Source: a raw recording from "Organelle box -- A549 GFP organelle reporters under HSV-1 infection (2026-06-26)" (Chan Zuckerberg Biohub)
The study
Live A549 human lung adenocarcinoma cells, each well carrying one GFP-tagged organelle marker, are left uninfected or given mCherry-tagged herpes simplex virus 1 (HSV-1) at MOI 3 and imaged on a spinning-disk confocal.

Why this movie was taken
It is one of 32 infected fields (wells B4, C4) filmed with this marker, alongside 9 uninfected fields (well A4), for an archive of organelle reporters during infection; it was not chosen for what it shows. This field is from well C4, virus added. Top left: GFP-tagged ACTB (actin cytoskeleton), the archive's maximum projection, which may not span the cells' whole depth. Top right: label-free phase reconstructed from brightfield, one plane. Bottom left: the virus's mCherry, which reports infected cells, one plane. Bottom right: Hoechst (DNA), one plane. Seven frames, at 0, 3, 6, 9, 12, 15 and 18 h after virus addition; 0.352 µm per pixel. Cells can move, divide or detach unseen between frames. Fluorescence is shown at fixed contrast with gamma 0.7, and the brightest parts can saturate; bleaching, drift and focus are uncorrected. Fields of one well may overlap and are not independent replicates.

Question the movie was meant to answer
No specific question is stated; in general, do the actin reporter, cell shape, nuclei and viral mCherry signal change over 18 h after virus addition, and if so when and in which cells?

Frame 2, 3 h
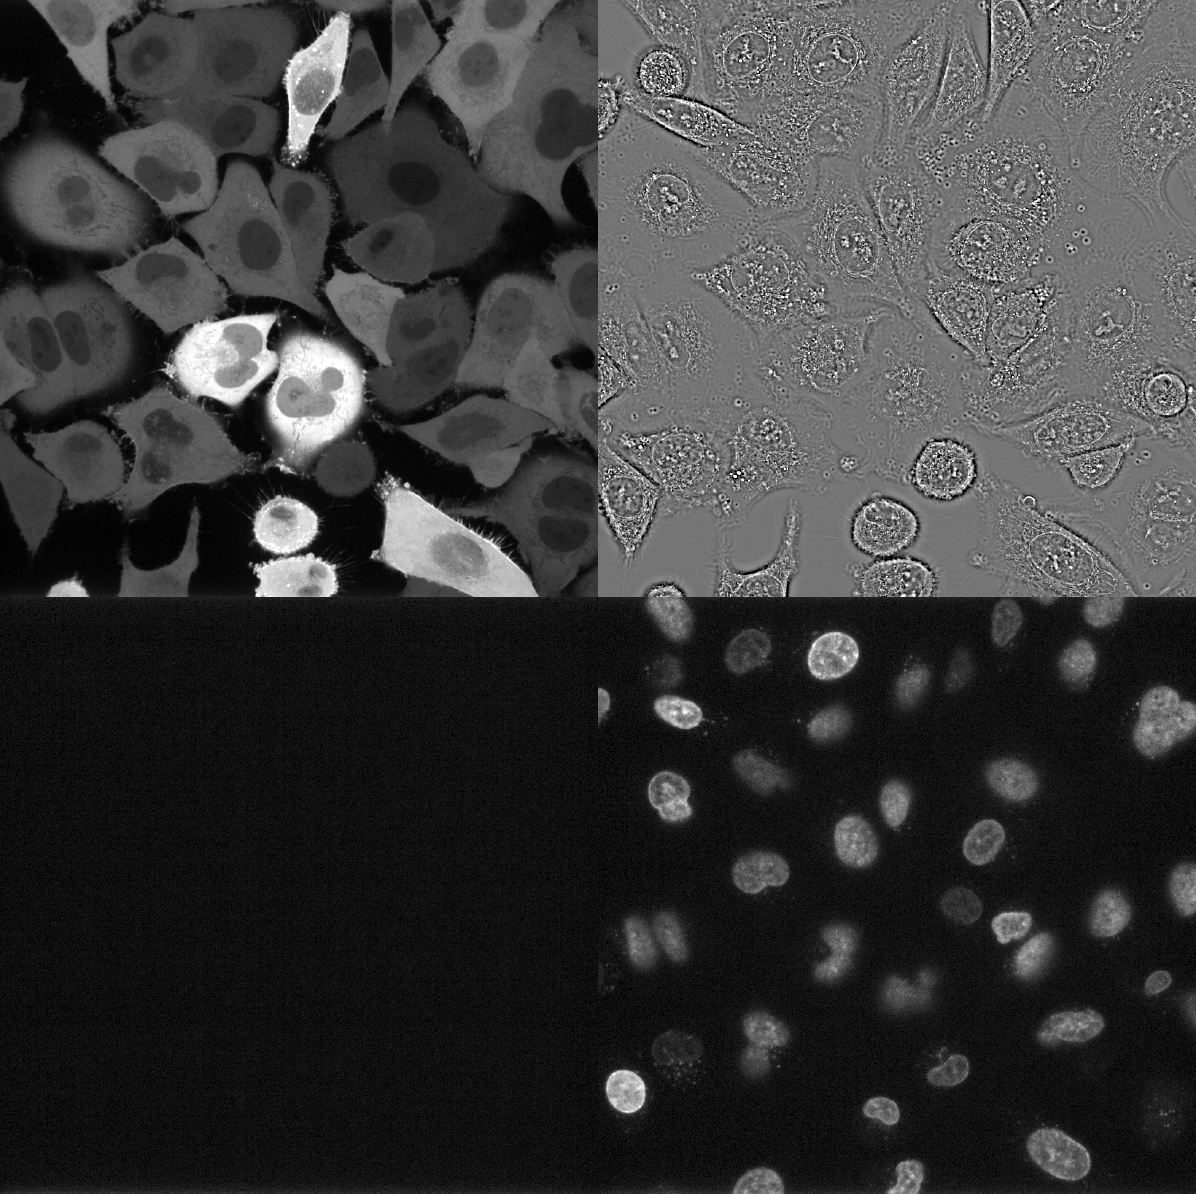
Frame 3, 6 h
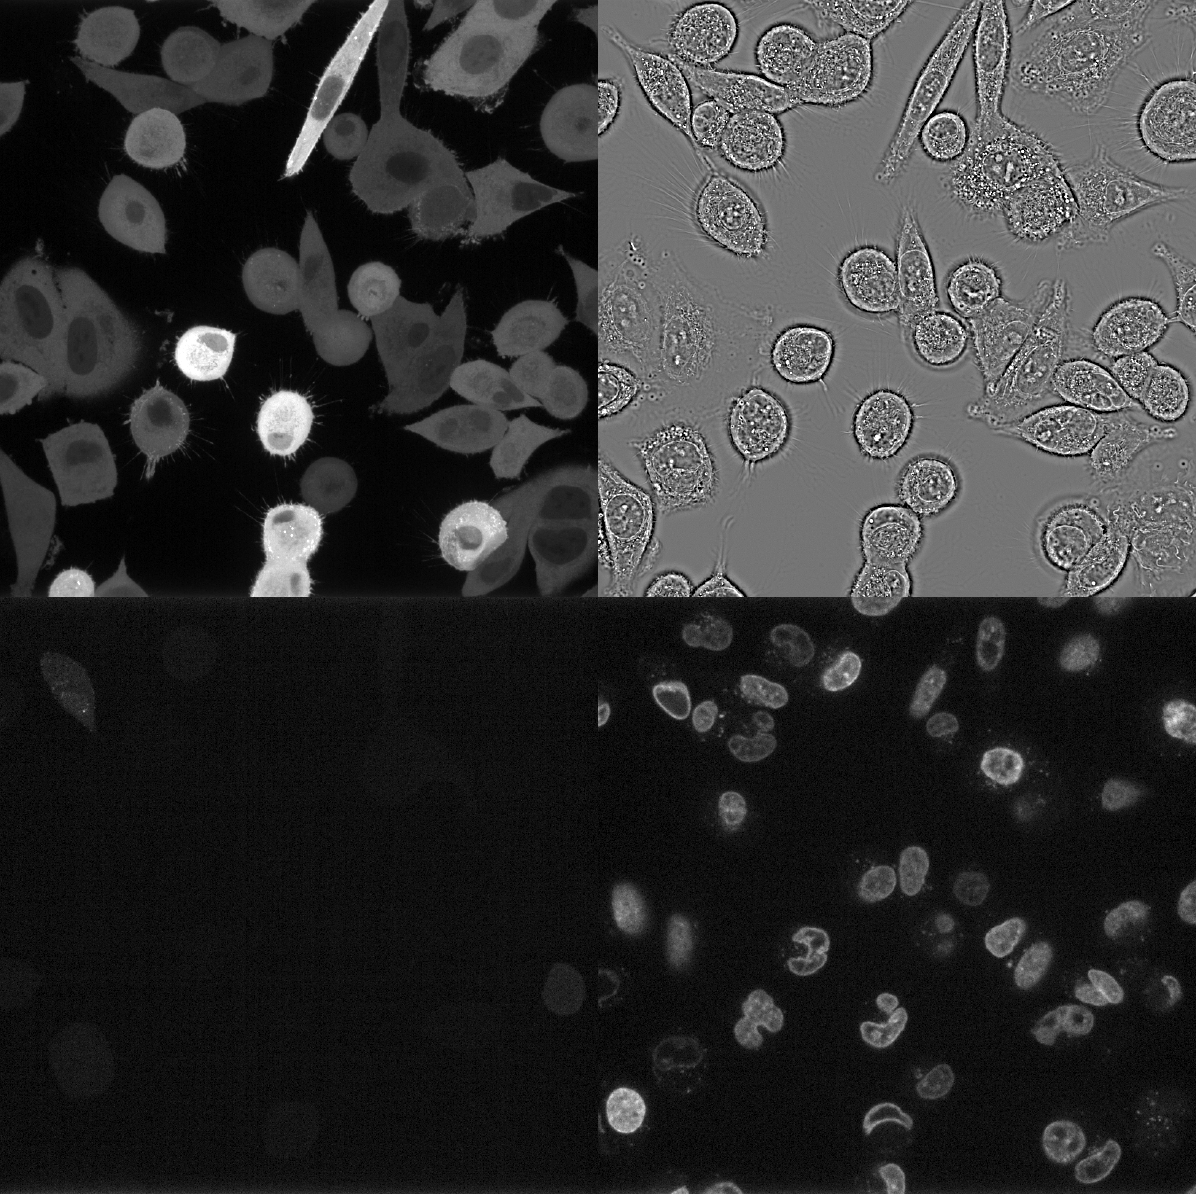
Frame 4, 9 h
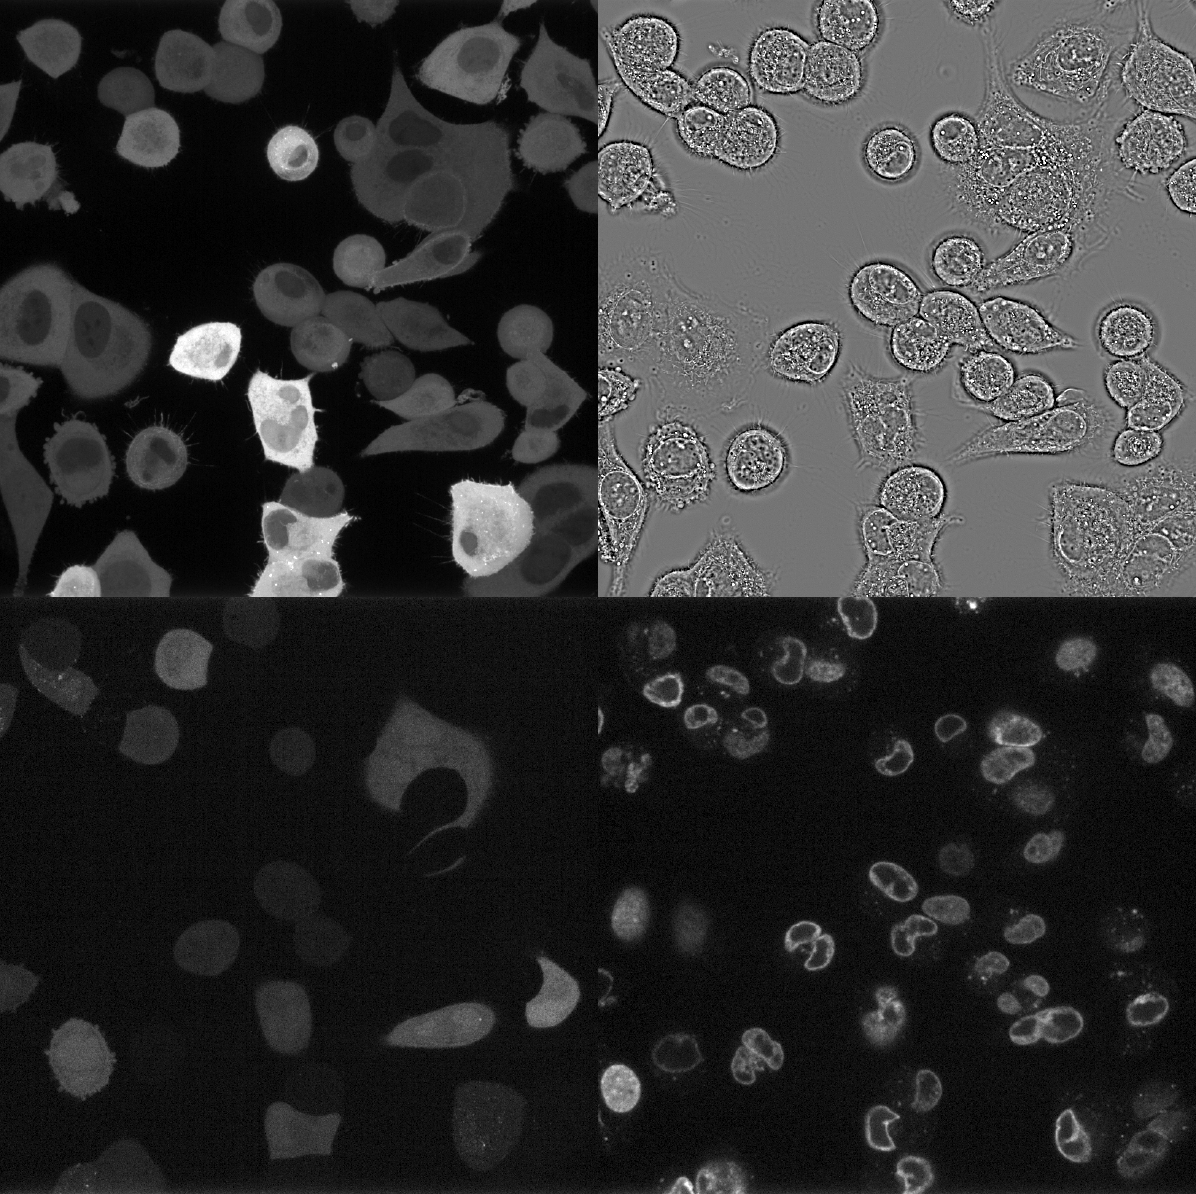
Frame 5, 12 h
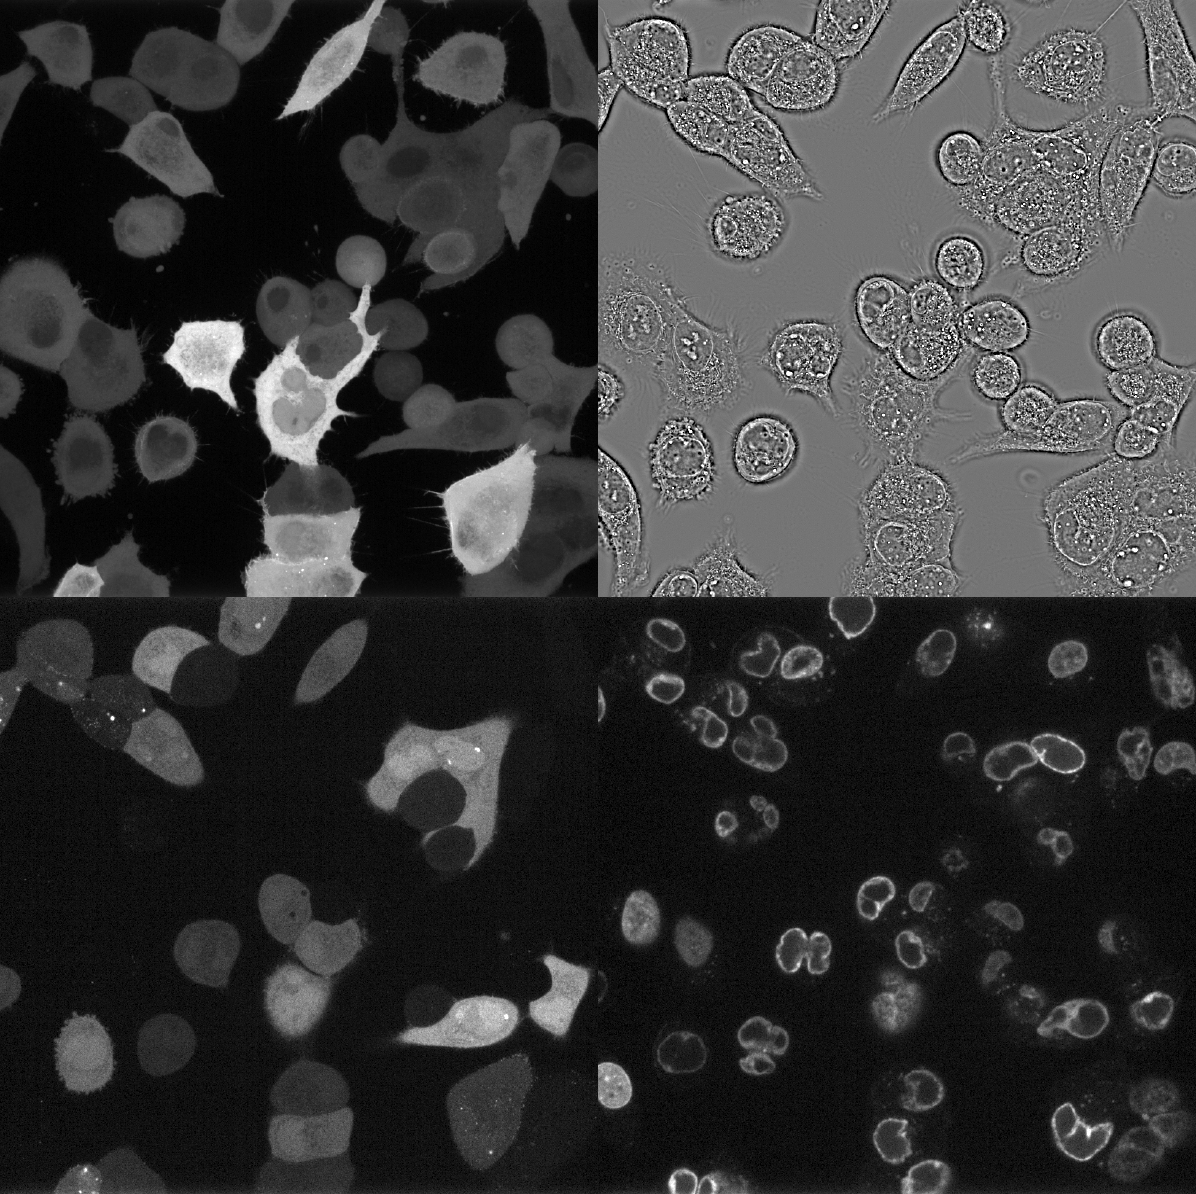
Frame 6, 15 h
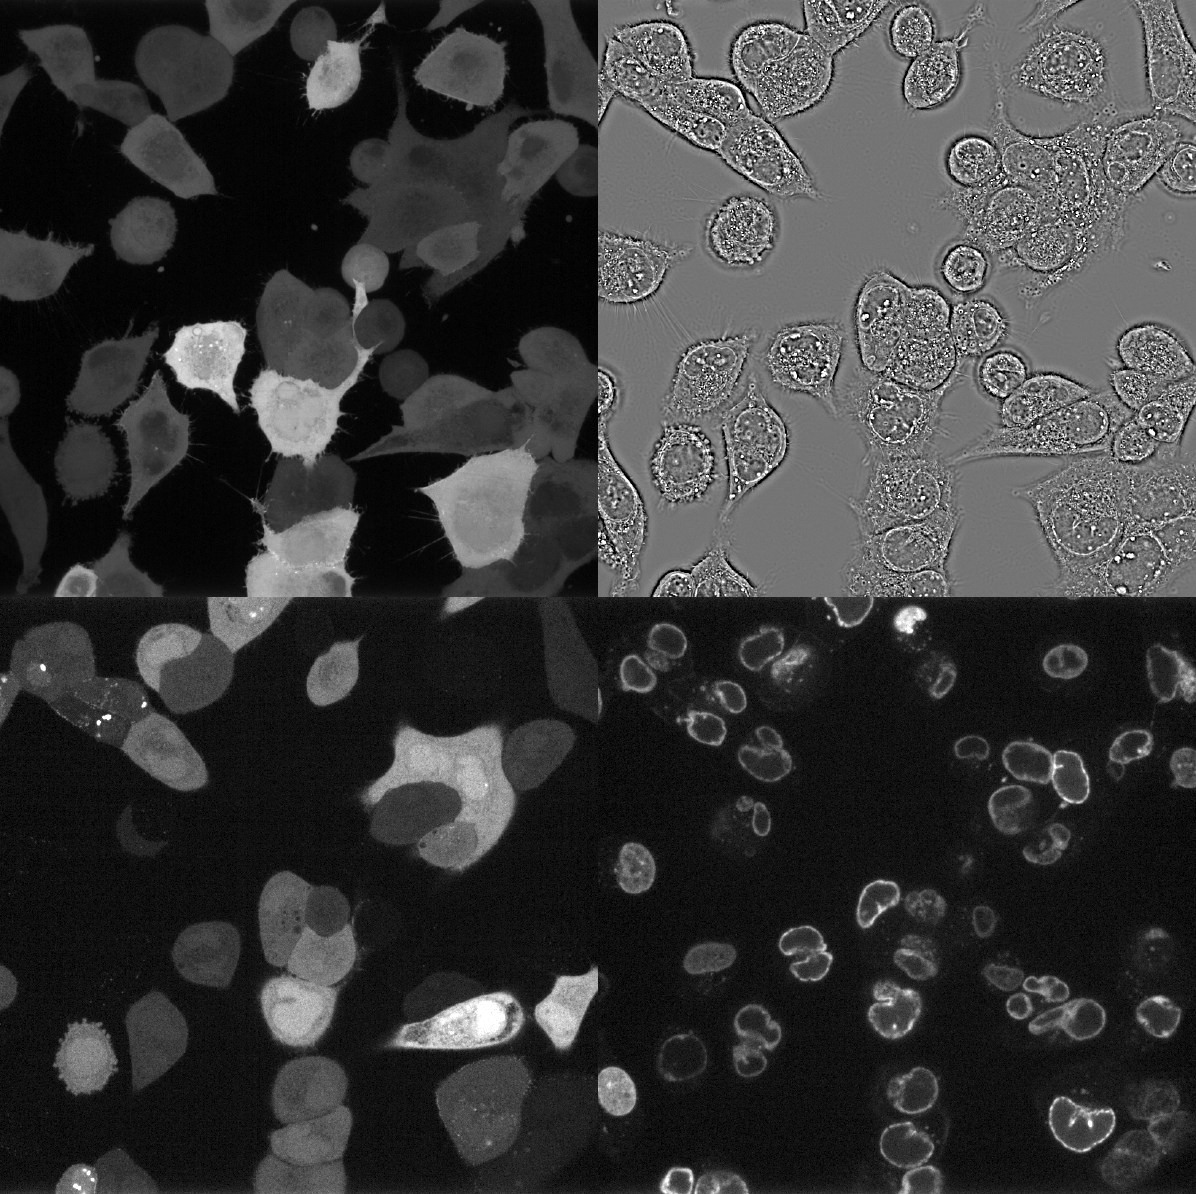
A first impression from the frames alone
Infected cells contract, rebuild their spread shape while expressing virus, then contract again. Seen: a few cells round by 3 h and most by 6 h, mostly without detectable mCherry. Several re-spread at 9-15 h while mCherry-positive, and three are compact again at 18 h. The notes report no such early rounding in uninfected fields. Established: HSV-1 commonly causes rounding, usually described as a cytopathic effect of infection. Inference: an early, reversible response to entry or inoculum may be separate from a late response to viral expression. With three-hour sampling, random shape cycling cannot be excluded for individual cells.

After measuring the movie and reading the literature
Herpes-infected cells shrink early; later regrowth unproven
In all four fields of virus-treated lung cells examined, but in neither of two untreated fields, cells lost about a quarter to a half of their covered area within six hours, while later re-spreading and re-shrinking, clear in a few cells, was no more frequent than chance.

The tests against the claim come first. The proposed contract, re-spread, contract cycle occurred in 13 of 61 tracked cells, where shuffling each cell's frames gives 13.7. Re-spreading alone occurred in 29 of 61 (27.4 expected), and drops at 18 h in 15 of 61 (11.9 expected; p=0.19). A fading-tolerant outline agreed. Mock-inoculum and inhibitor tests cannot be run here.

What survives is an early contraction. By 6 h, GFP-covered area fell 36-48% in 4 of 4 infected fields from two wells and rose in 2 of 2 uninfected fields from one well. A phase footprint, which does not use the GFP maximum projection, fell 24-41% with the same split, so projection haze may exaggerate the size but not create it. Nuclear counts did not fall.

The contraction coincides with a nuclear change. Hoechst moved towards the nuclear rim from 3 h in all four infected fields and in neither control. Only about 30 of 107 cells had detectable mCherry at 6 h, though 14 of 26 did in C4_12. Of 38 tracked cells that were compact and mCherry-negative at 6 h, 35 later became positive. This favours early infection over a separate entry response, but does not prove cause. Three compact cells never became clearly positive, and the control is not stated to be mock-treated.

The first reader's examples are partly right. In the main field, two of four named cells run the full cycle: the large bright cell (343 to 1210 to 387 um2) and the lower-right cell (456 to 1122 to 619). The very bright cell re-spreads without clear re-contraction; the spindle is irregular. Pooled area rose about 10% from 6-9 to 12-15 h (p=0.012), but no field is significant alone, and only 4 of 61 tracks never touched a neighbour, so overlap could contribute. Brighter mCherry cells were larger in 3 of 16 comparisons, which favours the reader but is uncorrected and sensitive to focus. The phase footprint fell clearly at 18 h only in the main field.

The nearest paper opened, PMC6249643, saw HSV-1 cytopathic effect from 8-10 h in HeLa, did not sample 3-6 h, and reported volume oscillation for vaccinia, not HSV. Vaccinia contraction then respreading is documented in PMC5425256. What remains new is modest: the 3-6 h timing in these A549-ACTB fields. Mechanism is untested.

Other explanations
1. Inoculum, medium or handling rather than infection: the record does not say A4 was mock-treated. Fits rounding before mCherry and the few compact never-positive cells. Against: nuclear rim change by 3 h and later mCherry in most compact cells. About 20%.
2. A separate entry response before viral gene expression (first reader): not supported. Nuclei change by 3 h, and most area loss in main and B4_15 comes at 3-6 h. mCherry is a lagging reporter. About 10%.
3. Unsynchronised shape fluctuation explains late cycles: fits the shuffle tests. About 75% for the late cycles; cannot explain the early loss. A control rate could not be measured (5 and 4 tracks).
4. mCherry-linked spreading: at 9 h brighter cells were larger in main (rho 0.41, p=0.02) and B4_15 (0.36, p=0.045), and at 12 h in B4_7 (0.48, p=0.04), which favours the first reader; but this is 3 of 16 uncorrected tests, none at 6 or 18 h, and rounded cells may leave the single mCherry plane.
5. Merged or overlapping outlines: only 4 of 61 tracks never touched a neighbour (0 of 4 cycled), so fused outlines or cell overlap could produce part of the 10% re-spreading.
6. Mitotic rounding: by eye, round control cells mostly carry condensed chromatin, unlike the mass rounding in infected fields.

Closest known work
Nearest: PMC6249643 (opened). Live holotomography, HeLa; HSV-1-GFP CPE from 8-10 h, sampled at 0, 8, 10, 12, 14, 16 h; abstract says vaccinia but not HSV or rhinovirus induced volume oscillations. Same: HSV-1 CPE over time. Differs: HeLa, MOI 10, volume rather than footprint, no 3-6 h frames. Left as new: the 3-6 h timing in A549-ACTB cells with control fields.
PMC5425256 (opened): vaccinia F11 drives contraction from 2 h, maximum about 3 h 40 min, then respreading. Same kind of shape sequence; different virus.
PMC10374626 (opened passages): fixed single-cell HSV-1 states; a smaller, rounder HeLa group is later in infection; no tracking.
PMC3185701 (opened passages): review of Rho GTPase signalling at HSV entry and US3-driven actin changes; possible mechanisms only.
PMC5676043 (opened passages): HSV-1 time-lapse; morphology used to predict infection; no shape cycle in passages read.
PMC3698045 (opened passages): A549 with HSV-1, CPE noted at 12 and 24 h.
PMC13431605 (not opened, abstract only): HSV-1 US3 and F-actin remodelling.

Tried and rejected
The first phase mask covered 98% of every frame and was discarded, replaced by a local-variance footprint. Half-maximum outlines at 0-3 h merged neighbours. Circularity scores were unreliable in crowded controls (rounded fraction 0.48 in A4_1 at 18 h from fragmentation). The isolated-cell test had only 4 tracks and cannot decide. Uninfected tracks were too few for a control cycling rate (5 and 4). Ten searches gave no HSV-1 early contraction/re-spreading report; an eleventh was refused, and older or closed actin papers may be missed.
Display and projection: GFP is a maximum projection with haze around thick cells at 0 h, which inflates the initial GFP area and its percentage loss; the single-plane phase footprint shows the loss at smaller size. Late GFP fading biases fixed thresholds low; an adaptive outline gave the same shuffle result. Three-hour sampling can alias faster shape changes.

